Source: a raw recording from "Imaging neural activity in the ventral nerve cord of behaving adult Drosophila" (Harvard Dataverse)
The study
The authors open the dorsal thorax of adult flies to allow two-photon imaging of the nerve cord and neck connective while the tethered animal moves its legs on an air-supported ball. They record neuron populations and sparse, genetically targeted cell classes.

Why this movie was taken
It belongs to a collection assessing the functional properties of Moonwalker Descending Neurons (MDNs). Earlier work showed that artificially activating these cells makes flies walk backwards; their natural activity was unknown. Left: x-z cross-section of the neck connective (0.145 µm/px horizontally; depth scale unknown, spots elongated by the optics). Cyan is GCaMP6s (calcium), red is activity-independent tdTomato, white is both. Spots are not individually identified and may include other axons; the fly's left/right is unrecorded. Each frame averages 2 scans, smoothed, with no added motion correction; changes shared by both colours suggest tissue motion. Right: infrared side view, one snapshot per frame, with yellow computed tint on pixels that moved; black where video is missing (video covers 0.8-245.4 s). 300 frames, 0.821 s apart, 0-245.4 s. Steps and walking direction are not resolved. No air puff was detected; there is no control group.

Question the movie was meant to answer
Does calcium in MDN axons change during spontaneous behaviour, and how, if at all, does it relate to the fly's movements?

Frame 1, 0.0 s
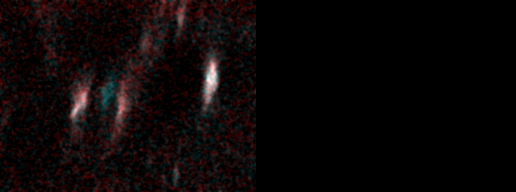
Moonwalker descending neurons carry commands from the fly's brain to the leg circuits of the ventral nerve cord. From other work, there are two per side, with cell bodies in the brain, and forcing them to fire makes a fly walk backwards. Their axons pass through the neck connective, which this optical section cuts across, so each appears as a short profile stretched in depth. When spikes travel down an axon, voltage-gated channels should admit calcium and GCaMP6s should brighten, fading over a second or more, so single spikes and steps will blur together. tdTomato ignores calcium and reports how much axon lies in the plane. The experiment asks whether these neurons become active when the fly moves of its own accord.

At the start, one isolated axon carries strong GCaMP6s and tdTomato together, while two neighbouring profiles across the connective are dominated by tdTomato, with moderate GCaMP6s. Between that pair lies a dim profile with GCaMP6s but almost no tdTomato, perhaps an axon expressing the reporters unequally. Fainter profiles may be other fibres. A single frame cannot separate resting calcium from expression level, so the bright axon need not be firing. Behaviour is not yet recorded, so the fly's state is unknown.

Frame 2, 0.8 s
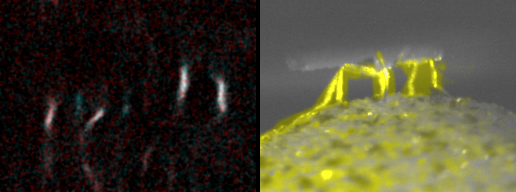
The fly is moving its legs on the ball: several legs and much of the ball's surface carry the motion tint, although this snapshot can't show the gait or direction. Its neck connective moves too, probably pulled by muscle contraction in the neck and thorax.

The bright axon, its counterpart across the connective and the dim GCaMP6s profile between them now all appear twice. In the bright axon both reporters double together, the copies lying about 5.5 µm apart, and the other two repeat with similar sideways spacing. Real neighbouring axons would have no reason to share one spacing across different fibres, whereas averaging two scans across a sudden tissue jump would produce it. So this probably isn't the two MDNs of each side coming into view, nor a second fibre type. Each profile may still contain both MDN axons of its side, too close together to separate.

GCaMP6s gains at most slightly on tdTomato in the main profiles, so no clear calcium rise accompanies this movement yet.

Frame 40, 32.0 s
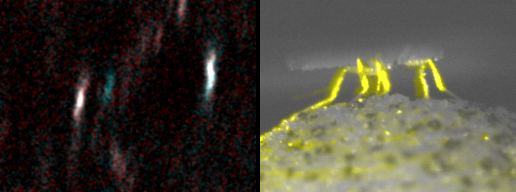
Calcium in the MDN axons probably rises and falls together on both sides of the connective more than once. GCaMP6s strengthens relative to tdTomato to a first peak at 5.7 s, then fades until both main profiles are tdTomato-weighted at 16.4 s. It jumps at 18.9 s, peaks again at 24.6 s, falls back to a clear low by 30.4 s, and is climbing once more at 32.0 s. Tissue motion should change both reporters together, so these swings in their ratio favour spike-driven calcium entry. The two sides follow the same course, as expected if they share a brain signal; in other flies, gap junctions are reported to make the four MDNs fire together (PMC13001486).

The relation to behaviour isn't simple. The ball moves widely both when GCaMP6s is high (5.7, 24.6 s) and when it is low (16.4, 30.4 s). The fly also pauses: it is nearly still at 18.1 s, just before the sharp rise, and again at 27.9 s, while calcium is falling.

At 11.5 s the main and dim profiles again double together, fitting a tissue jump between the two averaged scans.

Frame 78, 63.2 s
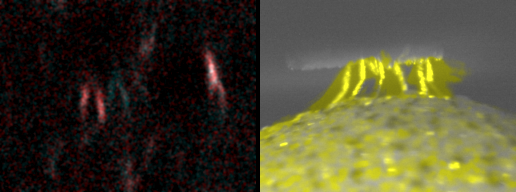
Calcium in the MDN axons surges on both sides, stays moderately high for many seconds, then falls. By 34.5-35.3 s GCaMP6s far exceeds tdTomato in the brighter axon and clearly exceeds it in its counterpart too, the strongest bilateral rise so far. The ratio then declines but stays raised, with a second lift around 43.5 s, until about 53 s; from 55.0 to 63.2 s both profiles are tdTomato-weighted. Because GCaMP6s fades within seconds, the long high phase probably needed repeated spiking, and the shared fall suggests that drive to both sides dropped together. The dim GCaMP6s profile is still visible at 58.3 s, which argues against a general loss of that signal.

Leg movement alone doesn't predict this calcium. The ball moves widely at 36.9 s with calcium high and at 63.2 s with it low. The fly stands almost still from 40.2 to 41.9 s while calcium slackens but doesn't reach its low level, and calcium lifts again as movement resumes. MDN drive may instead follow walking direction or arousal, neither resolved here.

At 42.7 s the main and dim profiles double together, strengthening the tissue-jump explanation.

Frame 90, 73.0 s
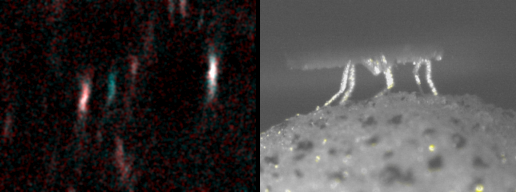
The fly stops, walks and stops again, and MDN calcium begins to rise while it stands still. The legs and ball are almost motionless from 64.0 to 65.7 s, moving from 66.5 to 71.4 s, and nearly still again at 73.0 s. During the first pause GCaMP6s climbs steadily relative to tdTomato, nearly doubling the ratio on both sides of the connective by 65.7 s, before stepping resumes. It rises only a little further, to a small peak at 68.1 s, then eases by 71.4 s although the legs still move. Spiking probably picked up at the stop and slackened before the walking bout ended.

By 73.0 s the brighter axon has balanced signals and its counterpart is tdTomato-weighted, well above the lowest ratio of each, so stillness doesn't mean minimal calcium.

The pauses settle the anatomy better: each main profile and the dim GCaMP6s one are single when the fly is still, whereas all three double at 66.5 s during movement. That strongly supports tissue jumps rather than separately resolved MDN pairs.

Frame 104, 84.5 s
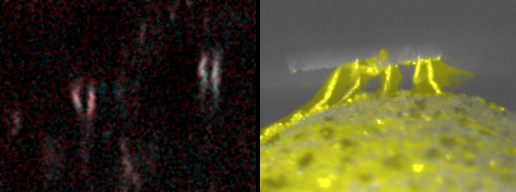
Calcium in the MDN axons probably rises while the fly is almost standing still, so this activity doesn't need walking. The ball stays put from 73.0 to 80.4 s, yet from about 76 s GCaMP6s strengthens relative to tdTomato on both sides of the connective, peaking near 78.8 s and exceeding it in the brighter axon profile. All profiles remain single, so no large tissue jump explains this, and the dim GCaMP6s profile doesn't brighten with them, which argues against a general signal gain. A middle leg changes posture slightly around then, so the drive could accompany a small adjustment, arousal or a movement out of view.

Vigorous leg and ball movement begins between 80.4 and 82.9 s, seconds after the rise. That order could reflect preparation to move, but one sequence can't show it. The ratio stays raised through 82.9 s and has slipped only modestly by 84.5 s, when the brighter axon still carries substantial GCaMP6s, so spiking may just be starting to slow. The axon profiles have doubled and dimmed together in both reporters, as expected from tissue motion.

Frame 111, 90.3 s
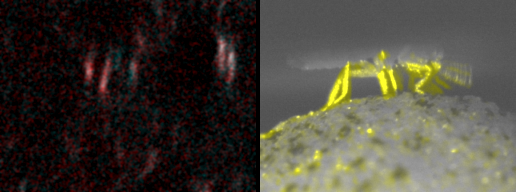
Calcium in the MDN axons probably falls, briefly recovers and falls again while the fly keeps moving its legs. Both main profiles are tdTomato-weighted by 86.2 s. GCaMP6s then strengthens at 87.0-88.6 s, clearly in the brighter axon profile and only modestly in its counterpart, before tdTomato dominates again on both sides by 90.3 s. A short burst of spiking could explain this, but the dim GCaMP6s profile also becomes clearer at 87.0-88.6 s, so a shift in tissue plane or shared activity remains possible.

The fly's behaviour changes too: the ball moves widely through 87.0 s, then much less by 88.6-90.3 s, although the legs stay active. At 90.3 s the legs at one end are folded with fast blur beside them, perhaps grooming. Low calcium here shows that leg movement alone doesn't keep MDN calcium high.

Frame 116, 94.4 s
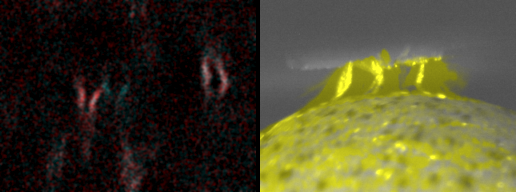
The fly goes from nearly holding the ball still to vigorous movement, while calcium in the MDN axons stays low or rises only slightly. The legs at one end are folded at 91.1 s and extended by 91.9 s, fitting a brief leg-directed act such as grooming before stepping resumes. Ball movement spreads from 92.7 s and is widespread by 94.4 s. GCaMP6s gains a little on tdTomato in the brighter axon at 91.9-92.7 s, but its counterpart remains tdTomato-weighted, and both favour tdTomato by 94.4 s. This weakens the idea that the rise before the 82.9 s bout was a general preparation to move. MDN drive may depend on the kind of movement.

By 94.4 s both main profiles have doubled with opposing tilts, as if the connective swung between scans. However, a separate tdTomato-rich profile lies beyond the dim one at 91.1-92.7 s, even while the main profiles are single, so tissue jumps don't explain every extra profile; it may be another fibre.

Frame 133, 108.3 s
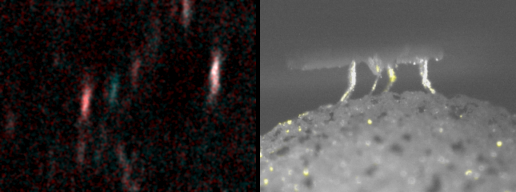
Calcium in the MDN axons probably makes one short rise, then stays low through a long stretch of vigorous movement. At 96.8 s GCaMP6s slightly exceeds tdTomato in the brighter axon and gains modestly in its counterpart, while the dim GCaMP6s profile brightens little, which favours a brief burst of spiking over a general signal gain. The ball's motion is weaker and patchier at that moment although the legs are active, so the burst could accompany a slowing or change of direction, neither resolved here.

By 99.3 s both profiles are tdTomato-weighted again, and they remain so through 105.9 s while the legs and ball move strongly. Sustained movement therefore doesn't require high MDN calcium; if this bout is forward walking, quiet backward-command neurons would make sense, but that is a guess.

At 108.3 s the fly stands nearly still. The axons sharpen into single profiles, and GCaMP6s recovers part of the way on both sides in proportion, though tdTomato still leads. As at the stop near 64 s, MDN calcium may begin to recover when movement ceases. The tdTomato-rich profile beyond the dim one reappears, supporting a separate fibre.

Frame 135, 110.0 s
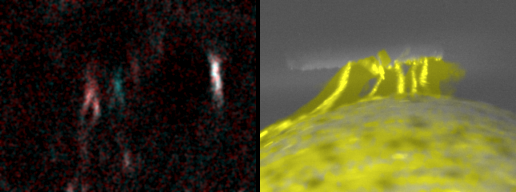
The fly breaks its pause and starts moving vigorously, and calcium in the MDN axons continues a small recovery that had already begun at the stop. At 109.2 s the legs have changed posture while the ball has only patchy motion; by 110.0 s ball motion is widespread. Over this time GCaMP6s gains slightly on tdTomato on both sides of the connective, the brighter axon coming close to balance without passing it and its counterpart remaining tdTomato-weighted. Most of the gain comes by 109.2 s, before the ball moves widely, so the spiking probably didn't simply follow vigorous stepping; the indicator is too slow to time it more closely.

The evidence is weaker than for the rise before the 82.9 s bout, because the change is small, the dim GCaMP6s profile also becomes a little clearer and the connective is moving. The counterpart forks in both reporters and the brighter axon bends, as tissue motion between scans would produce. This onset differs from that at 94.4 s, when the ratio stayed low, so MDN drive may depend on what movement the fly begins.

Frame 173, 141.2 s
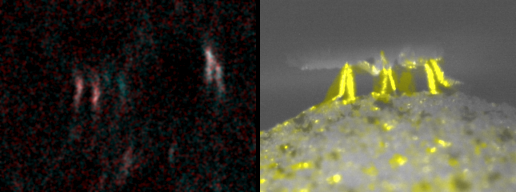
Calcium in the MDN axons makes two bilateral transients while the fly keeps moving. The small rise at 110.0 s doesn't last: tdTomato outweighs GCaMP6s on both sides of the connective through most of 115-120 s. The first transient peaks at 123.1 s, when GCaMP6s slightly exceeds tdTomato in the brighter axon and gains clearly in its counterpart, and has faded by 126.4 s. The second is larger and sharper: from a low at 133.8 s, GCaMP6s exceeds tdTomato in the brighter axon and nearly matches it in the counterpart by 135.5 s, then declines over about 3 s. A smaller rise comes and goes near 129.7 s. Tissue motion shouldn't shift the ratio on both sides, and the dim GCaMP6s profile doesn't brighten with the second peak, so bursts driven by a shared brain signal fit best.

The amount of movement doesn't explain them: the legs move throughout, and the ball moves widely both at 135.5 s, with calcium high, and at 133.8 s, with it low. The ball slows by 141.2 s without a clear rise. A change of walking direction remains possible but unresolved.

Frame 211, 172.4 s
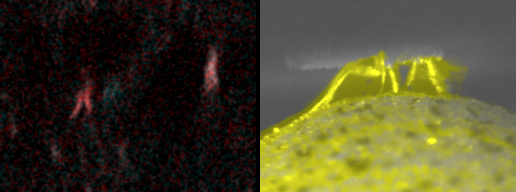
Calcium in the MDN axons stays low, then makes a bilateral rise that begins as the fly briefly stops. Both main profiles are tdTomato-weighted at 143-151.8 s, and remain low through a short stop near 142 s. At 152.7 s the ball stands still again; the ratio starts up in the brighter axon by 153.5 s and on both sides by 154.3 s, when the ball is still slow, and peaks at 155.2 s as ball motion returns. GCaMP6s then exceeds tdTomato in the brighter axon and comes close to it in the counterpart. The decline runs roughly in parallel on the two sides over the next 6 s despite vigorous movement, as expected if shared spiking stops and calcium clears, and a smaller bilateral rise follows at 165.8 s. By 172.4 s both are low.

The dim GCaMP6s profile also brightens around 156 s, so shared activity or a change in plane may contribute. Some frames are doubled or forked by tissue jumps, but the ratio moves smoothly through them.

A stop may therefore favour MDN drive without guaranteeing it: the stop at 142 s brings no rise. Direction remains untested.

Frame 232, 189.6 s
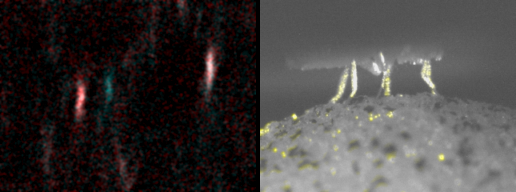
Calcium in the MDN axons stays low through another long bout of vigorous movement, and the fly then stops. From 175.6 to 187.1 s the legs keep changing posture and the ball moves, while tdTomato outweighs GCaMP6s on both sides; the ratio is lowest around 178-182 s and makes only a slight bilateral rise at 184-185.5 s. As in the bout before 105.9 s, these legs can evidently keep moving without strong MDN drive, as expected if the fly is walking forwards, which I can't confirm.

By 189.6 s the legs and ball are almost still. GCaMP6s gains on tdTomato in both main profiles at once, in the counterpart at least as much in proportion, although tdTomato still leads in each. This repeats the partial recovery at the pause at 108.3 s, and the matching change on the two sides makes display saturation of one sharpened profile an unlikely cause. MDNs might be mildly more active at rest than during such bouts, perhaps because walking circuits suppress them, but the change is too small to call a burst.

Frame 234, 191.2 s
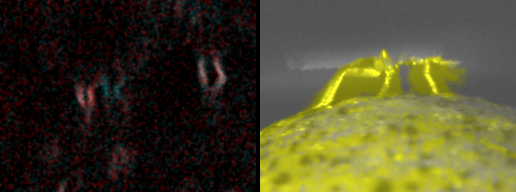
The fly breaks its pause and starts moving vigorously, without a clear rise in MDN calcium. At 190.4 s the ball is still nearly stationary, but motion tint appears beside one leg and faintly beyond the legs at one end, and the axons shift slightly. The fly may therefore start with small limb and body adjustments before moving widely at 191.2 s.

GCaMP6s gains no clear ground on tdTomato across this onset: the brighter axon stays near balance or slightly tdTomato-weighted, and its counterpart still favours tdTomato. This resembles the onset at 94.4 s, so a burst in these neurons seems unnecessary for starting to move; other descending pathways probably can do it. GCaMP6s is slow, however, and may not yet show spikes fired just before 191.2 s.

The brighter axon stays near balance even after dimming, so display saturation alone is a less likely explanation for its resting ratio. Both main profiles and the dim GCaMP6s one double together, again indicating a tissue jump.

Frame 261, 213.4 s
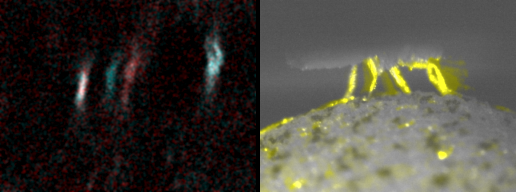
Calcium in the MDN axons makes one of its largest bilateral rises, comparable to that near 35 s. Both main profiles are tdTomato-weighted from 195.3 to 201.9 s while the legs and ball mostly move. The ratio begins to recover at 206.0 s and climbs steeply; by 209.4-210.1 s GCaMP6s is about twice tdTomato in the brighter axon and clearly exceeds it in the counterpart. Repeated spiking, driven by a brain signal reaching both sides, fits best. Both then decline in proportion, and at 213.4 s the brighter axon is still GCaMP6s-rich.

The dim GCaMP6s profile also brightens, so some activity may be shared. However, the neighbouring fibre remains tdTomato-rich at 209.4 and 213.4 s, which argues against a general gain in GCaMP6s or loss of tdTomato.

The ball slows sharply from 206.8 to 208.5 s, just as calcium climbs, moves more around 210-212 s, and slows again by 213.4 s, although the legs keep moving. MDN drive could accompany slowing or a reversal. Slowing isn't sufficient, since the brief stop at 194.6 s brings no rise, nor necessary, since calcium rose at 135.5 s with the ball moving widely.

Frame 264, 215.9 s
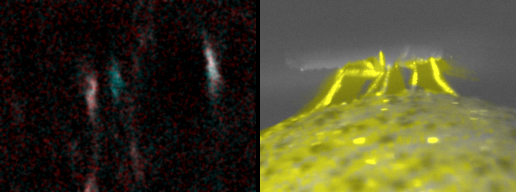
Calcium in the MDN axons is falling from its strong rise while the fly resumes vigorous movement. GCaMP6s is still clear in the brighter axon at 214.2 s, but is near balance with tdTomato by 215.9 s, when the counterpart is clearly tdTomato-weighted. A decline over a few seconds fits slowed or stopped spiking followed by calcium clearance and slow indicator decay. The dim GCaMP6s profile persists, which argues against a general loss of that signal.

Over the same period the legs change posture repeatedly and ball motion spreads from patchy to widespread. As around 84.5 s, calcium that was high while the ball barely moved declines into a vigorous bout. MDN drive could mark a change between movement states, or the timing could be coincidence.

The main and dim profiles double at 214.2-215.0 s and are single again by 215.9 s. The doubling places one copy of the counterpart against the dim profile, so that copy's apparent GCaMP6s at 215.0 s needn't mean a second burst.

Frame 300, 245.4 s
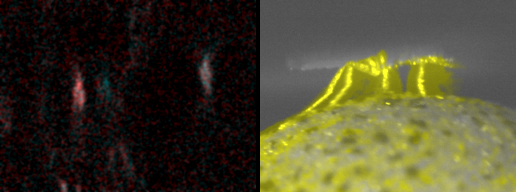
Calcium in the MDN axons falls, then makes several more bilateral transients before the end. From 218.4 to 221.6 s the legs and ball move vigorously and tdTomato outweighs GCaMP6s on both sides of the connective. The ratio jumps on both sides at 223.3 s, dips, and peaks higher at 226.6 s, just after the ball almost stops at 225.7 s. It stays intermediate until about 231.5 s, falls by 233.2 s, and rises once more at 236.4 s while the ball moves widely, then declines unevenly as movement continues. The counterpart stays lower than the brighter axon but rises with it each time, so a signal shared by both sides fits better than one-sided spiking. The tdTomato-rich profile returns beside single main profiles at 225.7 s, again fitting a separate fibre.

Overall, MDN calcium probably does change spontaneously, with many bilateral transients. Several begin as the fly slows or stops, but others arise during vigorous movement, and some stops pass without one, so the amount of movement predicts it only weakly. A link to backward walking is plausible but untested here, since direction is unresolved.

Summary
Moonwalker descending neurons (MDNs) carry brain commands through the neck connective to leg circuits in the nerve cord. Spikes admit calcium, which raises GCaMP6s relative to tdTomato, while tissue motion should shift both together. Two main profiles, one per side, are probably MDN axons; whether each contains both axons of a pair is unresolved. Extra copies seen during movement come from tissue jumps between averaged scans.

Their calcium rose repeatedly and almost in step on the two sides (correlation of the ratios 0.95). It peaked at 5.7, 18.9 and 24.6 s, surged at 34.5-35.3 s, stayed raised until about 53 s and was low from 55.0 to 63.2 s. It rose again from 64.0 s as the fly stopped, and at 77-79 s while it stood almost still, before a vigorous bout by 82.9 s. Further bilateral peaks came at 123.1, 135.5, 155.2, 209-210 (matching the one near 35 s), 223.3, 226.6 and 236.4 s. Calcium stayed low through long moving bouts at 99.3-105.9 and around 175-202 s.

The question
Partly answered. Calcium in the presumed MDN axons does appear to change during spontaneous behaviour: GCaMP6s rose relative to tdTomato on both sides many times, including in unsaturated parts of the profiles, a pattern tissue motion explains poorly. Axon identity and shifts in plane leave some doubt.

The relation to movement is weak. Calcium tended to climb as ball motion slackened (64-66, 152.7-155, 207-209 s), but the overall correlation between its change and ball motion is only about -0.2. Other rises came during wide ball motion (123.1, 135.5, 236.4 s), some stops brought none (142.0, 194.6 s), and movement began without a clear rise at 94.4 and 191.2 s. Whether MDNs were active during backward walking can't be tested, because direction is unresolved.

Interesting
First, several rises began as the fly slowed or stopped, and that at 77-79 s preceded movement. MDNs might signal changes between movement states, or reversals too brief to see. Confidence is low, since a second trial from the same fly shows the tendency only faintly. Tracking ball rotation and aligning many transients to its velocity would test this.

Second, the two sides rose and fell together, with the counterpart's ratio a roughly constant two-thirds of the brighter axon's, and they were also closely matched in that second trial. Shared drive fits, and gap junctions that synchronise the four MDNs have been reported (PMC13001486). The fixed offset suggests unequal expression or sampling rather than lateralised drive. Recording during turns, and uncoupling the cells, would test this.

Third, the dim GCaMP6s-dominated profile persisted, brightening with the main axons around 156 and 208-210 s but not at 77 or 136 s. It may be another fibre with partly shared input; its existence is fairly sure, its activity uncertain. Tracing it anatomically and repeating with an MDN-only driver and motion correction would test this.

